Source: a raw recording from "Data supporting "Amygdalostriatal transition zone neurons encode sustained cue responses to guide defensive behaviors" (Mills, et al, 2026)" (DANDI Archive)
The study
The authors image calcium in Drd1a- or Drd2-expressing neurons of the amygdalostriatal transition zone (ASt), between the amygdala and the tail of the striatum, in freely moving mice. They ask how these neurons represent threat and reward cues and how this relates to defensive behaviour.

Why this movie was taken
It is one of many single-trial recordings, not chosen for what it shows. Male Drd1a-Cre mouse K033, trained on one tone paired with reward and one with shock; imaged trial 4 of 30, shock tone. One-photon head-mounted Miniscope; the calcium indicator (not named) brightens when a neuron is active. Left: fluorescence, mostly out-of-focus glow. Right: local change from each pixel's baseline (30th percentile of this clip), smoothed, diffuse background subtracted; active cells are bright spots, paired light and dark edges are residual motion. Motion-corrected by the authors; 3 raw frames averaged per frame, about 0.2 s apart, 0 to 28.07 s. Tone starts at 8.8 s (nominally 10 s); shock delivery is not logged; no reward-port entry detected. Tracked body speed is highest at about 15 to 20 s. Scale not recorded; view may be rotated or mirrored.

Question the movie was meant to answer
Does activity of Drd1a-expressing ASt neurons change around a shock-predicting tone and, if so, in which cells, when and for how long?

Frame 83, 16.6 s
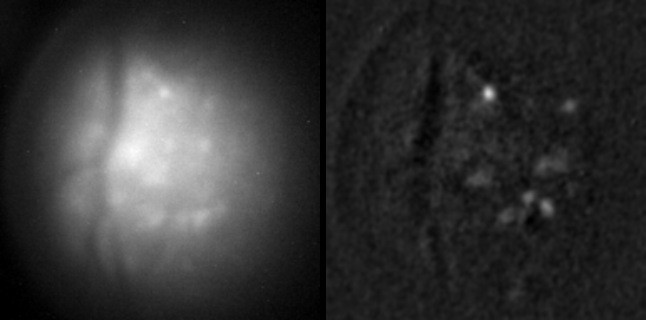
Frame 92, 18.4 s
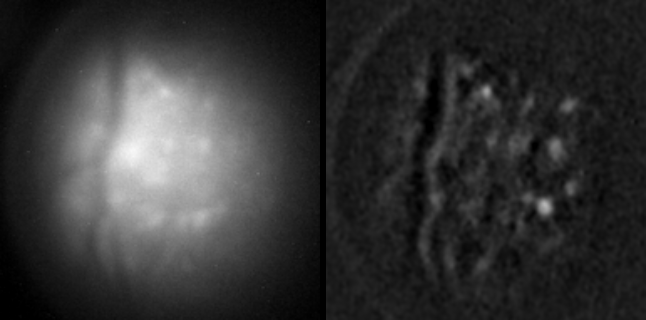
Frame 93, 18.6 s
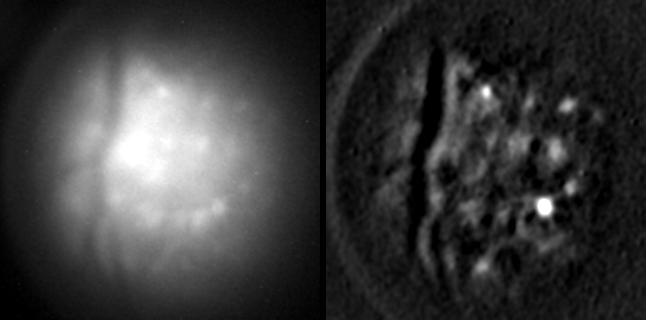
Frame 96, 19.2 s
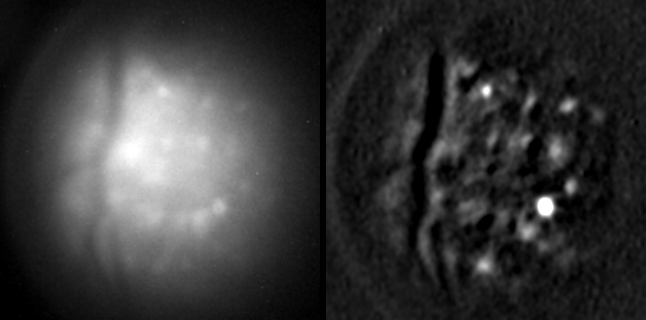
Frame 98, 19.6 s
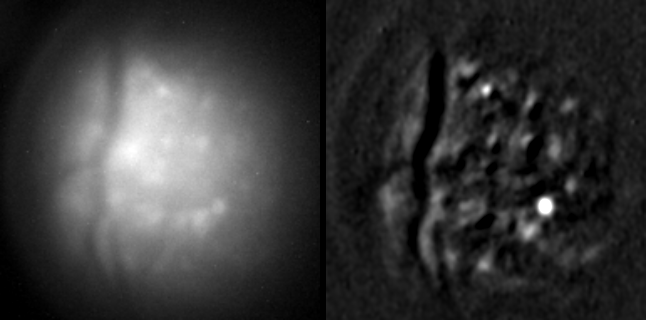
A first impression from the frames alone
The neurons active late in the tone are largely the ones the volley then drives. The soma that dominates at 18.6 s sits at the same place as the lower-group soma first visible at 15.1 s and bright again by 18.4 s. The upper soma that was brightest at 16.6 s, the far cell and one of the neighbouring pair also jump in the volley. Cells that burst before the tone or after the trial are not evident in it. Inference: the pre-volley cells may form an anticipatory or primed ensemble, nearer threshold when the strong input arrives. The main alternative is a focal-plane change during running that makes one set of cells visible throughout this window.

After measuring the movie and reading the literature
A few late-tone cells also join the volley
In one trial from one mouse, 3 to 5 of about 10 brain spots active in the last seconds of a warning tone, while the animal ran, also brightened sharply at the probable shock; the rest did not clearly do so, and nothing here shows that the cells had been primed.

The deciding test, many shock trials of this mouse with speed and focus covariates, cannot be run on the movies available, and the overlap tests that could be run are mostly not significant after motion correction. What follows concerns 7-11 late-active spots in one trial.

These Drd1a neurons show sparse, individually timed calcium transients, then a field-wide volley at 18.6 s, about when the 10 s tone should end. The shock is not logged; calling the volley a shock response is inferred.

Seen: the soma that dominates the volley was active from 15.1 s, in the same place within about 1 px once an image shift of about 1.3 px is removed. It was back at baseline at frame 91, then rose from 0.3 to 30.6. The upper soma and far cell also jump, as does a weaker cell near (188,244). Of ROIs with the strongest volley responses, 3/6, 3/5, 4/7 and 4/6 (realigned) were late-active; none of these strong ROIs had burst before the tone.

Against the claim: after realignment only 3/10 or 3/7 late-active ROIs jump (5/11 or 5/9 with cleaner background), against 4-5 of 20-25 others; Fisher p 0.075 to 1.0. Rank correlation is 0.52 as supplied but 0.14-0.39 realigned, 0.09-0.34 without the dominant cell. The pair member named by the first reader is uncertain: the new spot lies 10-12 px away. In one setting 4/13 pre-tone ROIs pass the lower volley threshold.

Could processing have made it? Three-frame averaging explains most of the brightening at 18.4 s, and the 30th-percentile baseline and local background affect which spots count. Residual motion inflates the correlation. They do not explain the dominant, upper and far cells, whose transients precede the volley in unsmoothed traces. Image shift in the late tone averages 0.2 px and sharpness is unchanged; a z shift is not excluded. The map overlap with the volley increment is 0.41 (null to 0.21), 0.25 without the dominant soma.

Untested: cause and mechanism. The mouse runs late in the tone and faster at the volley, so cue, movement and time are confounded. Mixed tuning suffices: in PMC9897731 (opened), about half of tone and movement-ON D1R neurons of the ventral tail striatum also respond to footshock. The source paper examines cue-shock co-responsiveness in Fig. S14, which I could not view. Left as new is only a within-trial comparison, not secure.

It repeats in 0 of 3 other paired movies, one of them reasonably testable (K035, similarity 0.04).

Verdict: three to five overlapping cells of a known kind; 'largely' is not established and priming is unsupported.

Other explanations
1. Chance or temporal adjacency: about 18%. FOR: 3/10 vs 5/21 after realignment (p 1.0), most realigned Fisher tests above 0.05; neighbouring epochs resemble each other anyway (mid vs late tone 0.59); the increment map falls to 0.25 without one soma, null limit 0.21. AGAINST: overlap points the same way in every setting printed; increment map 0.41; the burst at 26.1 s gives 0.03 in the same type of test.

2. Focal-plane or lateral shift during running: about 15% as main cause. FOR: the image moves 1.2-1.45 px in x at the volley, vessel contrast drifts through the tone, and the rank correlation weakens on realignment. AGAINST: late-tone shift averages 0.2 px, sharpness 3.13 vs 3.10; cells rise and fall at different times; map overlap survives shift, blur and zoom regression. A z shift cannot be excluded.

3. Anticipatory or primed ensemble nearer threshold: about 5%. FOR: the strongest volley cell was late-active, and strong volley ROIs are mostly late-active. AGAINST: about half or more of late-active ROIs do not jump in the realigned data; the dominant cell was at baseline just before; the upper cell barely exceeds its own late-tone peak; no repeat in K035; no excitability measure.

4. Multiplicative glow brightening static structure: contributor only. Static, shift, blur and zoom maps explain 20% of volley variance; overlap survives their removal.

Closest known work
Nearest opened: PMC9897731 (Kintscher et al., eLife 2023). Same: miniscope imaging of Drd1a-Cre neurons in ventral tail striatum beside the amygdala during auditory fear learning; 45/163 D1R neurons respond to footshock; about half of tone and movement-ON responders in training also respond to footshock; more movement-ON responders during the tone than outside it. Differs: trial-averaged response classes, different task. Left as new: only a within-trial, cell-by-cell comparison of late-tone activity with volley size, in one trial, not statistically secure.

PMC13592531 (source; opened): same task and region, CS-US co-responsiveness with unpredicted shock; no late-tone/volley comparison found.

PMC11723578 (central amygdala valence and salience) and PMC9203051 (D1/D2 olfactory tubercle cue-outcome imaging): abstracts in search only; cue and outcome coding in single cells of other structures.

PMC4759206 (lateral amygdala Arc neurons, intrinsic excitability, recruitment into memory traces): abstract only; the excitability idea, tested by other means.

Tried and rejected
A registration script failed on an unsupported argument and a cross-movie script printed nothing; both rewritten. A 17-ROI test gave Spearman 0.88 for late mean vs volley amplitude and 0.72 vs increment; not relied on, because the set is small and the image shifts at the volley, giving false negative increments at cell edges. Whole-field least-squares registration found almost no shift (0.1 px), biased by the brightening cells; vessel and lens-edge patches agree, and an imposed shift was recovered. A check repeated the overlap test with no, tissue-based and vessel-based realignment, two backgrounds and several thresholds; six of the Fisher tests shown fall below 0.05 as supplied or vessel-realigned, none with tissue realignment, and none is corrected for the number of settings. The vessel-based shift becomes unstable by frames 97-98, after the volley frames used, and the last lines of that output were cut off. Cross-movie values for 6921 and 6865 are not counted as evidence of absence.

